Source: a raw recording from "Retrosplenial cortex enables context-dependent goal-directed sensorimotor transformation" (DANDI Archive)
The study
Thirsty head-fixed mice can earn water by licking within 1 s of a 3 ms whisker deflection, but only during one of two background noises; licking after a 10 ms tone is always rewarded. The authors ask how context affects cortical activity between sensation and movement.

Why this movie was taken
It is one of many sessions imaging the left dorsal cortex through the cleared skull, not chosen for its content. Awake mouse RD043; GCaMP6f in layer 2/3 excitatory neurons (line inferred): brighter means more population calcium, but blood volume and movement also alter brightness. One widefield dF/F panel, -2.0% (black) to +3.7% (white), relative to each pixel's 25th percentile; no haemodynamic correction, single cells unresolved. Anterior right, lateral up, midline at bottom; top right corner is outside the brain. Approximate positions (x, y, %): whisker S1 (36,42), whisker S2 (34,26), auditory (26,18), tongue/jaw S1 (61,41), tongue/jaw M1 (74,52), anterolateral motor (80,66), whisker M1/M2 (70,81), retrosplenial (43,90). Pixels 27.8 µm; 200 frames, 0.15 s each (15 raw frames averaged), 0-29.85 s. Pink noise (whisker unrewarded): 2.9 s whisker, first lick ~3.2 s, no water; 12.7 s no stimulus, no lick; 21.5 s tone, first lick ~22.0 s, water; 29.0 s no stimulus, lick after the clip. Other movements unlisted.

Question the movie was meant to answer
Does cortical brightness change around the whisker, tone, no-stimulus and licking events, where, and in what order?

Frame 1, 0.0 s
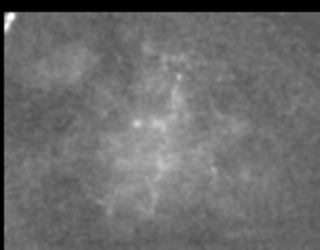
Limb somatosensory cortex is already moderately active in this awake mouse about 3 s before the whisker deflection, while most other areas sit closer to baseline. Layer 2/3 excitatory neurons carry GCaMP6f, so spiking lets calcium into the cells and raises population fluorescence, though 0.15 s bins and indicator decay blur fast sequences. In other work, a brief deflection reaches contralateral whisker S1 through the thalamus, with S2 following closely, then frontal motor areas; tones engage auditory cortex, and licking engages tongue/jaw sensory and motor areas. The task probes how context gates that passage: pink noise makes the whisker worthless here, while the tone still earns water.

The raised area lies medial to whisker S1, probably in forelimb and hindlimb S1, about 1.5% above baseline, so posture or paw movement may be driving it, although no movement record confirms this. A weak diffuse patch overlaps auditory cortex and the cortex just behind it. That patch could reflect ongoing activity, perhaps driven by the noise, but a single frame cannot show this. The frontal and midline cortex is raised only slightly. The sharpest contrast is thin, branching lines and spots that look like surface vessels, so blood volume or slight brain movement probably contributes to it rather than neuronal calcium alone.

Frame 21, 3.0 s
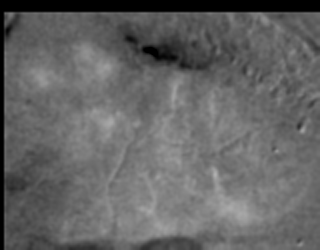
The whisker pathway has probably just responded: about 0.1–0.25 s after the deflection, two compact patches brighten at whisker S1 and whisker S2, each by about 1.6%. Neither was clear at 2.5 s, and they match the two focal responses that a whisker stimulus evokes in other mice (PMC8285666), so thalamic input and S1–S2 connections probably drive layer 2/3 here even though the whisker is worthless. Whisker M1/M2 rises too, but more weakly and as part of a band along the midline. All share one bin, so their order is unresolved. Cortex near and behind auditory cortex also rises, perhaps from stimulus sound or arousal.

The mouse is probably also moving before its first detected lick: relief-like vessel edges and dark midline and lateral zones indicate brain shift. Shift alone brightens the midline in a GFP control mouse of this study, so the M1/M2 and midline part is the least certain. Tongue/jaw areas show no comparably clear focus.

Earlier, limb S1 peaked at 0.2–0.3 s and faded by about 1 s. At 2.0 s it and the cortex behind it brightened again, to about 2%, and faded by 2.7 s. Preceding the stimulus, these bursts were spontaneous or movement-related. The initial auditory patch faded by 0.5 s, weakening a sustained noise explanation.

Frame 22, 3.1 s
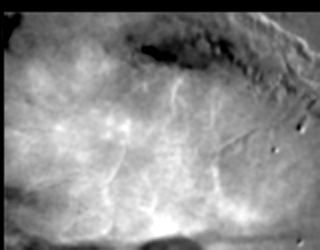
Activity has probably spread from the whisker areas into a broad, movement-related cortical state as the mouse begins to lick (first lick about 3.2 s, probably within this bin). Whisker S1, whisker S2 and whisker M1/M2 stay raised, with M1/M2 stronger, but the biggest gains, about 1.7–2.4%, lie outside them: limb/trunk S1, the parietal and posterior cortex behind it, and a medial focus just anterior to the retrosplenial position, probably medial motor or hindlimb cortex. In other work, body movement and arousal drive such widespread activation, through motor-related and sensory feedback signals plus neuromodulators. Tongue/jaw S1, tongue/jaw M1 and anterolateral motor cortex rise less and form no clear focus, so this does not look like a selective licking signal.

The parietal surge follows the whisker patches by one bin, although it could be a separate movement response. Brighter vessels and stronger dark relief along the lateral edge indicate brain shift. In a GFP control mouse licking in the same task, the midline and its veins brighten by about 1% with no calcium signal, while limb S1 hardly rises, so the medial focus here is the most suspect and the limb surge is probably mostly neuronal; stimulus-evoked blood volume is usually slower.

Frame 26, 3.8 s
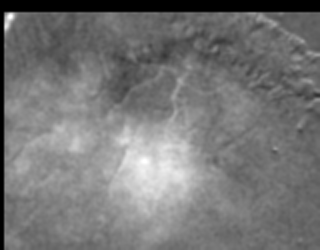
The broad activation has condensed into a strong response medial to the line joining whisker S1 and tongue/jaw S1, where forelimb S1 probably lies. This focus appears within one bin, by 3.3 s, just after the first lick. It reaches the display ceiling, hiding its true peak, then extends toward whisker S1 at 3.5 s and fades by 3.8 s, leaving a weaker centre slightly further back, perhaps in limb/trunk S1. A paw or postural movement accompanying the unrewarded lick could drive it through touch and proprioceptive feedback, but no movement record confirms this.

Whisker M1/M2 declines by 3.6 s and is nearly gone by 3.8 s, while the medial focus lags at about 40% of its peak, so most of the global state collapses before limb cortex settles. A patch near auditory cortex peaks around 3.5 s, then fades. Tongue/jaw S1, tongue/jaw M1 and anterolateral motor cortex still form no distinct focus. Dark lateral relief also weakens as the brain probably returns toward rest, so some of the widespread decline, especially at the midline, may be mechanical.

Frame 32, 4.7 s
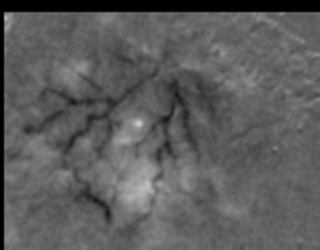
Blood flow is probably now catching up with the activity burst. Surface vessels, likely arteries dilating, darken from about 4.1 s, starting with a medial posterior branch. The network spreads through somatosensory cortex by 4.5 s and is strongly dark at 4.7 s. In other work, active neurons and astrocytes trigger dilation about a second later, and haemoglobin then absorbs the light. The last step is abrupt and coincides with weaker lateral relief, so brain movement may contribute, but uniformly dark branches fit added blood better than paired bright and dark shift edges.

Limb S1 meanwhile fades and fragments. Its central spot fades after 4.2 s, a more medial one flares at 4.3–4.5 s, and small foci beside whisker S1 peak at about 4.2–4.5 s. These could be local columns responding to continuing paw or whisker movement. A patch just behind auditory cortex also peaks near 4.5 s. Rising blood volume probably exaggerates the neuronal decline. Tongue/jaw and anterolateral motor areas still form no strong focus.

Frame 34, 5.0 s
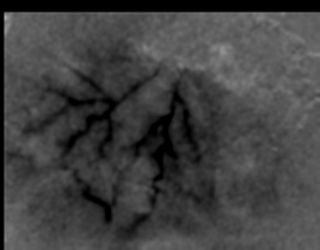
The delayed blood response now dominates over the calcium signal. The arterial branches darken and broaden over both bins, and many reach the display floor by 5.0 s, so their apparent width overstates dilation. They fan from the lateral side toward the midline, as middle cerebral artery branches do. The tissue between them also darkens, most around the branches in forelimb S1, probably because arterioles and capillaries are filling about 1.7 s after the limb response. This continued growth along the same tree, while lateral relief softens, strengthens dilation over brain movement as the main cause.

The small focus just medial to whisker S1 collapses by 4.8 s and is gone by 5.0 s, faster than its surroundings, so local firing has probably ended too. Limb S1 and the patch behind auditory cortex fade more gradually, where lost activity and added absorption cannot be separated. Whisker M1/M2 also dims, while lateral anterior cortex is largely spared; neither tongue/jaw area forms a clear focus.

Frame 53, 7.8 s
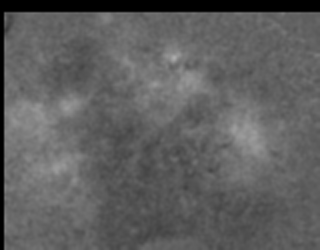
The blood response peaks and clears, letting regional activity show again. Darkening holds at its deepest from about 5.1 to 5.7 s, as it spreads from arterial branches into limb S1 and the medial posterior cortex, probably because downstream microvessels fill. Lateral branches fade first, by 5.8 s; medial ones linger past 6.3 s and are nearly invisible by 7.8 s, consistent with arteries returning to resting diameter. A bright lateral band with a dark posterior corner at 5.8 s is gone by 6.3 s, so it is probably brain movement.

Posterior cortex, probably visual, swings from near the floor to bright patches within 0.5 s, so renewed calcium probably adds to blood clearance. These patches change place through 7.8 s, suggesting spontaneous or arousal-linked activity, as no stimulus is listed.

By 7.4 s the first clear focus at tongue/jaw M1 appears, with patches lateral to tongue/jaw S1; both persist at 7.8 s. Orofacial movement could drive them, but none is recorded.

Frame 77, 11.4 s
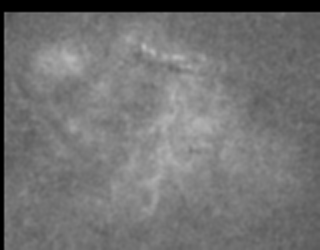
The cortex is between trials, and its activity looks spontaneous or movement-linked. At 8.1 s a compact focus flares just anterior to whisker S1, probably in anterior whisker or perioral cortex, for about one bin. The tongue/jaw M1 focus fades by 8.4 s and becomes a dark zone by 9.0 s, probably from calcium decay plus a delayed local blood-volume increase. No lick is listed, so both foci may reflect other orofacial movement.

Posterior, probably visual, cortex stays patchy; a curved streak behind whisker S1 is brightest at 9.3 s and gone by about 10 s. Just anterior and medial to tongue/jaw S1's neighbour, forelimb S1, a patch arises at 10.7 s, and by 11.4 s it merges into a broader rise across limb S1, which an unlisted paw or postural movement could drive. A focus just behind auditory cortex peaks sharply at 10.9 s with no tone listed, then becomes broader and weaker by 11.4 s.

Branches along the earlier arterial tree look pale from about 8.4 s, but no paler by 11.4 s than before the whisker trial, so the arteries have probably returned to their resting diameter. The lateral vessel's paired bright and dark edges, stronger from 10.2 s, instead suggest slight brain shift.

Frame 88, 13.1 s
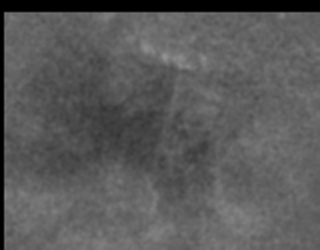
Limb somatosensory cortex fires a brief burst that ends around the no-stimulus event, so it is probably spontaneous or driven by an unlisted movement. The auditory-area focus and earlier limb rise fade by 11.7–12.0 s. By 12.0 s, activity restarts as a small spot just medial to whisker S1 and a patch in limb S1. It surges by 12.3 s, strongest medially, probably in hindlimb/trunk S1, and reaches the edge of whisker S1. At 12.4 s the medial peak softens while posterior, probably visual, patches brighten. By 12.8 s most of it is gone, and the 12.7 s event evokes no clear new focus.

By 13.1 s whisker S1, limb S1 and the cortex behind them sink below their surroundings. The darkening is diffuse and the arterial branch still looks pale within it, unlike the artery-led dimming after the lick. A local drop in firing could contribute, but equally quick, diffuse dimming without a dark arterial tree also follows brief movements in a GFP control mouse of this study, so microvascular filling or brain shift could explain it without any change in firing. Medial posterior cortex and a weak patch near whisker M1/M2 are spared.

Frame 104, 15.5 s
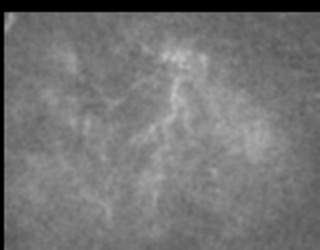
Cortical activity resumes after the lull as brief regional bursts, then recruits orofacial motor cortex, with no stimulus or lick listed. The dark zone lifts across limb S1 by 13.5 s as a band brightens from near tongue/jaw S1 toward medial parietal cortex, with a separate focus just behind whisker S2. Both largely fade by 13.8 s. So quick a rebound does not settle whether firing or blood caused the 13.1 s dimming, because similar dips in a GFP control mouse also clear within about 0.5 s.

Activity then flares behind whisker S1, probably in anterior visual or parietal cortex, at 14.3 s, fades by 14.7 s, and returns as an oblique posterior band at 15.0 s. Meanwhile a focus grows from faint at 14.3 s to clear by 15.0 s near tongue/jaw M1, bordering anterolateral motor cortex, and is still present at 15.5 s. It resembles the 7.4 s focus, so unlisted orofacial movement may drive both.

The arterial tree brightens along its length by 15.0–15.5 s, probably from narrowing. The general brightening at 15.5 s may therefore partly reflect lower blood volume.

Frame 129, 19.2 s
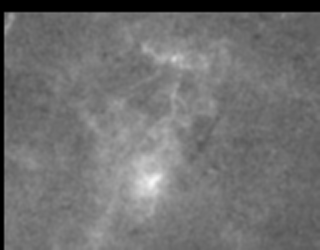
Between trials, activity keeps arising in short regional bursts and ends with a strong one in medial somatosensory cortex, with no stimulus or lick listed. The tongue/jaw M1 focus is at its brightest, about 1.6%, at 15.6 s. By 16.1 s a compact spot just behind whisker S2 and a broader patch over and behind auditory cortex brighten, with a weaker spot in limb/trunk S1. The spots are gone by 16.6 s; the auditory patch lingers faintly.

The tongue/jaw M1 focus collapses after 15.8 s into a dark zone by 16.1 s, then recovers by 17.4 s. This repeats the earlier rise and fall there, probably through calcium decay plus local blood filling or reduced firing. Posterior, probably visual, cortex dims and partly recovers alongside it, then lateral posterior cortex dims diffusely at 18.0–18.6 s. The arterial tree stays pale, so large-artery dilation is an unlikely cause.

Tongue/jaw S1 and adjacent, probably forelimb, S1 brighten at 18.6 s. By 19.2 s the dominant focus lies in probable hindlimb/trunk S1, with a weaker rise reaching whisker S1. Postural or hindlimb movement could drive it. A fresh dark streak near tongue/jaw S1 hints at brain shift, but cannot explain this focus.

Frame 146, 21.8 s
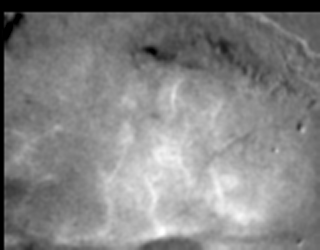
Anterior whisker and perioral S1 and frontal motor cortex fire together in a strong burst before the tone, then about 0.3 s after it a broad state, probably linked to movement, takes over ahead of the first detected lick (~22.0 s). The probable hindlimb/trunk S1 focus is gone by 19.6 s, leaving the pale arterial tree. At 20.4 s faint patches appear in posterior, probably visual, cortex and near tongue/jaw M1. Within one bin, by 20.6 s, cortex between whisker S1 and tongue/jaw S1 jumps to about 3.5%, alongside a second focus of about 2.5% between whisker M1/M2 and anterolateral motor cortex. No deflection or lick is listed and the brain barely shifts, so active whisking or face movement is a likely driver. The frontal focus is largely gone by 20.9 s, leaving separate spots in whisker S1, perhaps groups of barrel columns, which weaken by 21.3 s as tongue/jaw S1 brightens until 21.5 s.

Auditory cortex stays flat at 21.6 s, 0.1–0.25 s after the tone. By 21.8 s whisker M1/M2, limb S1 and medial cortex dominate, as around 3.1 s, and a patch returns faintly between whisker S1 and tongue/jaw S1. Tongue/jaw M1 rises without a focus. Lateral vessels flipping from bright to dark indicate brain shift, so body movement probably precedes the lick and inflates part of the rise.

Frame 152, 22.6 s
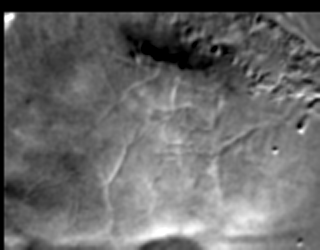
The broad movement-linked state peaks as the mouse first licks for water (~22.0 s), then narrows to midline and frontal cortex. Whisker M1/M2, already high, barely gains by 21.9 s, while limb S1 nears its maximum, several spots return in whisker S1, and the focus between whisker S1 and tongue/jaw S1, faint at 21.8 s, becomes strong. It overlaps the site of the 20.6 s burst and probably lies in lip or anterior whisker-pad cortex, so facial movement or contact with the spout could drive it. Because it starts about one bin before the recorded lick, spout contact by the detected lick is unlikely to be its only cause.

The whisker spots weaken by 22.4 s, and the perioral focus and limb S1 by 22.5–22.6 s, while whisker M1/M2 and the medial focus stay raised. Continuing movement or arousal could sustain them, but persistent relief at the lateral edge suggests the brain stays displaced, which brightens the midline by itself in a GFP control mouse. A modest patch just medial to auditory cortex is weakening at 22.6 s, too late to be clearly the tone response. Tongue/jaw M1 remains diffuse.

The same displacement makes the lateral darkening unreliable. No dark arterial tree has appeared yet, so blood filling probably does not explain the limb decline.

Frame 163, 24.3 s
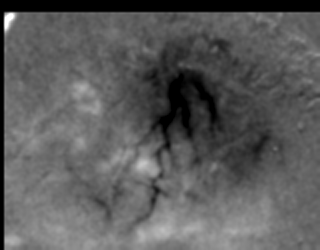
Blood filling and renewed limb activity now overlap. From about 23.0 s, some 1.2 s after the limb S1 surge began, the arterial tree darkens from its lateral end, then spreads toward the midline and broadens to the display floor by 24.3 s. Lateral relief softens at 23.7 s, returns at 24.0 s and fades again while the arteries stay dark, so dilation fits better than brain shift.

Meanwhile probable forelimb S1 flares by 23.3 s and fades after 23.4 s, as a spot further back, probably limb/trunk S1, brightens and outlasts it. Paw or postural movement during drinking could drive both, although added blood exaggerates the fading. A patch medial to auditory cortex, behind whisker S2, also strengthens to a sharp peak at 23.9 s and weakens by 24.3 s, too late for a brief tone response.

Tongue/jaw M1 lies beside a growing dark zone and vessel streak, probably local blood filling.

The midline and whisker M1/M2 brightness fluctuates with the relief, so brain displacement probably contributes to it alongside any continuing movement command or arousal.

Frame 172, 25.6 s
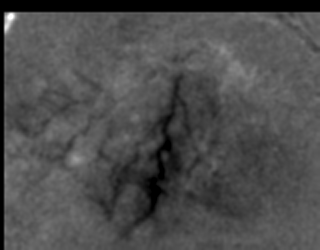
Blood filling is moving from lateral to medial arterial branches, while a separate activity burst crosses posterior, probably visual, cortex. The lateral branches are widest at 24.6–24.8 s and thin steadily by 25.6 s as the medial trunk darkens and thickens, consistent with dilation ending upstream while it persists or arrives downstream. A dark band at the tree's lateral end vanishes between 24.8 and 24.9 s as relief returns, too fast for vessel narrowing alone, so brain movement contributes.

Posterior cortex brightens broadly by 24.8 s and fades from 25.2 s, perhaps through arousal or self-motion signals. Thin dark branches appear there by 25.5–25.6 s, probably its own arterioles dilating. The limb/trunk S1 spot fades by 25.5 s amid this filling. The dark zone beside tongue/jaw M1 becomes diffuse and reaches whisker M1/M2, probably through microvascular filling plus calcium decay. A modest patch lateral to tongue/jaw S1 emerges from 25.2 s, resembling 7.4 s; orofacial movement or blood clearance could explain it.

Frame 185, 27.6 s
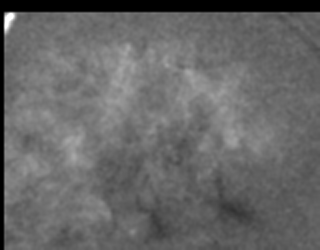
The blood response moves from arteries into the tissue, peaks and clears, and then lateral and orofacial cortex brightens. The medial arterial trunk thins by 25.9 s, and a diffuse dark zone covers limb/trunk S1 and medial cortex by 26.3 s. Downstream microvessels probably fill, but such a quick spread suggests reduced firing or movement contributes. It comes about 4.3 s after the first lick, later than the previous peak, perhaps because activity continued during drinking. It recedes toward the midline by 27.0 s and is nearly gone by 27.6 s, leaving a streak near whisker M1/M2.

Posterior, probably visual, cortex keeps a small focus at 26.7–27.0 s beside a transient dark patch. Whisker S2 and its surroundings brighten by 27.0–27.3 s, as a diffuse focus bordering anterolateral motor cortex grows by 27.3 s; by 27.6 s it has shifted back onto tongue/jaw M1 and sharpened. It resembles the 7.4 s focus and again follows blood clearance, so vascular rebound, not just unlisted orofacial movement, could explain both.

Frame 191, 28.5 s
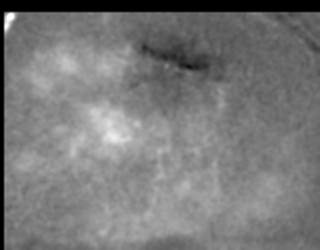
A spontaneous burst lights up the whisker network, then a broad, probably movement-linked state begins about 0.5 s before the no-stimulus event. The tongue/jaw M1 focus peaks at 27.9 s and fades by 28.2 s, while medial parietal and posterior limb cortex darkens slightly around 27.9 s and recovers by 28.4 s; residual blood volume or reduced firing could explain this dip. A compact focus just behind auditory cortex appears within one bin at 28.2 s with no tone listed. Small spots in medial whisker S1 strengthen by 28.4 s, perhaps through whisking.

By 28.5 s whisker S1 and whisker S2 flare together, by about 1.6% and 1.3%, with a weaker rise at whisker M1/M2 and the midline; the auditory-area focus becomes broader and weaker. These are the same sites, at nearly the same strength, as at 3.0 s, but no deflection is listed, so self-generated whisking or movement can recruit this network too. The medial rise also resembles 3.1 and 21.8 s, supporting a movement or arousal origin for such states. A sharp lateral vessel streak appearing simultaneously indicates brain shift, which may inflate the medial rise. The dark streak near whisker M1/M2 vanishes in that same bin, so blood filling alone probably cannot explain this streak.

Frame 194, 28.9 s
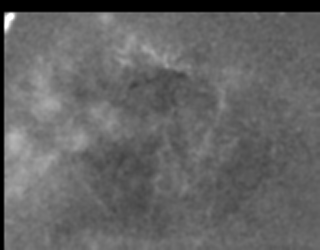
The broad state collapses before the no-stimulus event, while activity moves from whisker S1 into posterior, probably visual, cortex. The whisker S1 flare softens into a ring by 28.7 s, as limb S1 rises diffusely and posterior patches brighten. By 28.8 s whisker S1 has faded and the most posterior patches peak, then weaken by 28.9 s. This could be spread between neighbouring areas or separate responses to whisking and arousal.

Limb and parietal cortex darken sharply by 28.9 s, with a weaker dark zone between tongue/jaw and whisker motor areas. The arterial branches stay pale, so this resembles the 13.1 s lull. Calcium decay after the burst probably explains part of it, but such quick diffuse dimming also follows brief movement in a GFP control mouse, so blood volume or brain shift may account for the rest without reduced firing. It was starting before 29.0 s, so the event did not trigger it.

The lateral streak flips to bright by 28.7 s and the whisker M1/M2 patch is gone by 28.8 s, so the brain's return from its displaced position probably accounts for part of the medial decline.

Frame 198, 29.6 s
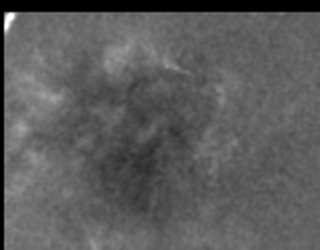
The lull deepens across somatosensory cortex through the no-stimulus event (29.0 s), which evokes no clear new focus. Probable limb/trunk S1 and parietal cortex darken further by 29.3 s, and the dark zone reaches whisker S1. Because it continues a decline already under way, calcium decay and perhaps reduced firing contribute, but the diffuse shape would also fit blood filling of small vessels after the whisker flare about 1 s earlier, and the frames cannot separate these. Pale vessel outlines within limb S1 weaken by 29.6 s without a dark arterial tree replacing them, so any arterial change is slight.

Posterior, probably visual, patches fade by 29.3 s, then small lateral ones partly return. A patch at or just lateral to whisker S2 condenses from 29.4 s and is clear by 29.6 s. Spontaneous activity or unlisted orofacial movement could drive it, although the neighbouring vessel edge changes too, so slight brain shift may contribute.

The mouse licks only after the clip, and tongue/jaw M1 and anterolateral motor cortex show no distinct preparatory focus yet.

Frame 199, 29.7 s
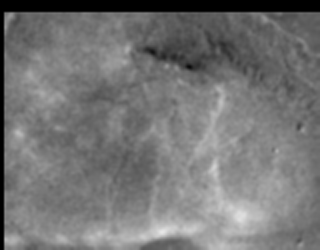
A broad, probably movement-linked state begins within one bin, about 0.7 s after the no-stimulus event and before the mouse's first lick, which falls after the clip. Whisker M1/M2 gains a compact focus, about 2% brighter, and midline cortex brightens as a band, while frontal and tongue/jaw cortex rises diffusely. Limb S1 starts to climb in the same bin, by about 1.0–1.5%, but from so low a level that it and parietal cortex still look comparatively dark. Whisking, postural movement or arousal could drive this, and the pattern closely matches 21.8 s.

The brain also shifts sharply: the lateral vessel flips from bright to dark, the lateral edge gains relief, and a rounded dark zone cuts into the midline. Displacement therefore probably inflates the midline rise, and the bright branches near both tongue/jaw areas follow vessels, so they are not evidence of selective lick preparation.

Pale branches reappear within limb S1 in the same bin, too fast for arteries to empty, so the shift probably sharpens them.

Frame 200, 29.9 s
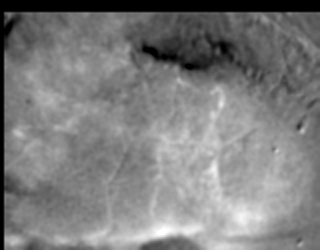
The broad, probably movement-linked state keeps building in somatosensory cortex as the clip ends, still before the recorded lick. Probable forelimb S1, between whisker S1 and tongue/jaw S1, gains about another 1%, continuing a climb that began in the previous bin, and posterior, probably visual, patches rise too. Whisker M1/M2 gains only slightly and becomes broader. Limb S1 and motor cortex therefore start together at this time resolution, and motor cortex simply rises faster at first; paw or postural feedback could add the later limb gain, although the dark zone they start from makes their true timing hard to judge.

Brain displacement is also growing: the lateral vessel reaches the display floor, the posterior lateral corner turns dark, and pale branches sharpen across somatosensory cortex. It probably inflates the midline gain most. Tongue/jaw M1 and anterolateral motor cortex rise only diffusely, so the frames show general movement or arousal more clearly than selective lick preparation, and the lick itself lies beyond the clip.

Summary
Layer 2/3 neurons raise GCaMP6f calcium when they fire. Touch reaches whisker cortex through the thalamus, movement and arousal recruit much wider cortex, and active tissue then draws in blood, which darkens the image. Here, compact patches at whisker S1 and whisker S2, with a weaker rise at whisker M1/M2, brightened at 3.0 s. A broad, probably movement-linked state followed at 3.1 s, then a strong probable forelimb S1 response at 3.3 s, around the first, unrewarded lick. Arteries darkened from 4.1 s, the tissue was darkest at about 5.1–5.7 s, and it had largely cleared by 7.8 s. Between trials, brief bursts moved among limb, whisker, posterior and orofacial cortex, including a compact probable hindlimb/trunk focus at 19.2 s and a strong joint burst of anterior whisker/perioral S1 and frontal motor cortex at 20.6–20.7 s. After the tone, the broad state returned at 21.8 s, with limb and perioral cortex peaking around 21.9 s; arteries darkened from about 23.0 s, with diffuse darkening until about 27 s. Whisker S1 and S2 flared again at 28.5 s without a deflection, and frontal, midline and limb cortex brightened at 29.7–29.9 s as the brain shifted, before a lick outside the clip.

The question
Partly. At 3.0 s the whisker areas brighten together, one bin before the broad state (3.1 s) and two before the limb response (3.3 s). Their internal order is unresolved, and because the same sites brighten almost as strongly at 28.5 s with no listed deflection, whisking or other movement may contribute at 3.0 s. The tone evokes no auditory focus 0.1–0.25 s later; broad activity and a faint perioral focus at 21.8 s precede the detected lick and peak around it. No-stimulus events evoke no clear focus: activity is already fading at 12.7–13.1 s and 28.9–29.6 s, and the rise at 29.7 s is late and motion-contaminated. Recorded licks show no distinct tongue/jaw M1 focus. With one trial per condition and only one noise context, context effects cannot be judged.

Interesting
1. A dark arterial tree follows both licking episodes (about 4.1–6.3 s and 23.0–26 s), but not the bursts at 12.3, 19.2 or 20.6 s. A similar tree forms in a calcium-insensitive GFP mouse, so arterial dilation is fairly certain. Licking is not the trigger by itself: in another session of this mouse a tree followed a trial with no recorded lick, and none closely followed a lick. Widespread, prolonged activity or arousal may be needed. Haemoglobin-sensitive reflectance imaging with pupil and body video would test this.

2. Orofacial cortex is active between recorded licks: a focus near tongue/jaw M1 at 7.4, 15.0–15.6 and 27.3–27.9 s, and perioral S1 with a more medial frontal focus at 20.6 s. It could reflect chewing, grooming, whisking or undetected licks. Confidence is low to moderate for the first and third, which coincide with blood clearance, and higher for 20.6 s, which is strong, focal and free of visible brain shift. Jaw and whisker video or electromyography, with haemodynamic correction, would separate these.

3. Limb and parietal cortex dims quickly after bursts (13.1 and 28.9 s) while arteries stay pale. Post-burst inhibition or loss of sensory drive could cause a dip in firing, but confidence is very low, because a GFP mouse shows equally quick, diffuse dimming without dark arteries after brief movement. Silicon-probe recordings during corrected imaging would show whether firing falls.

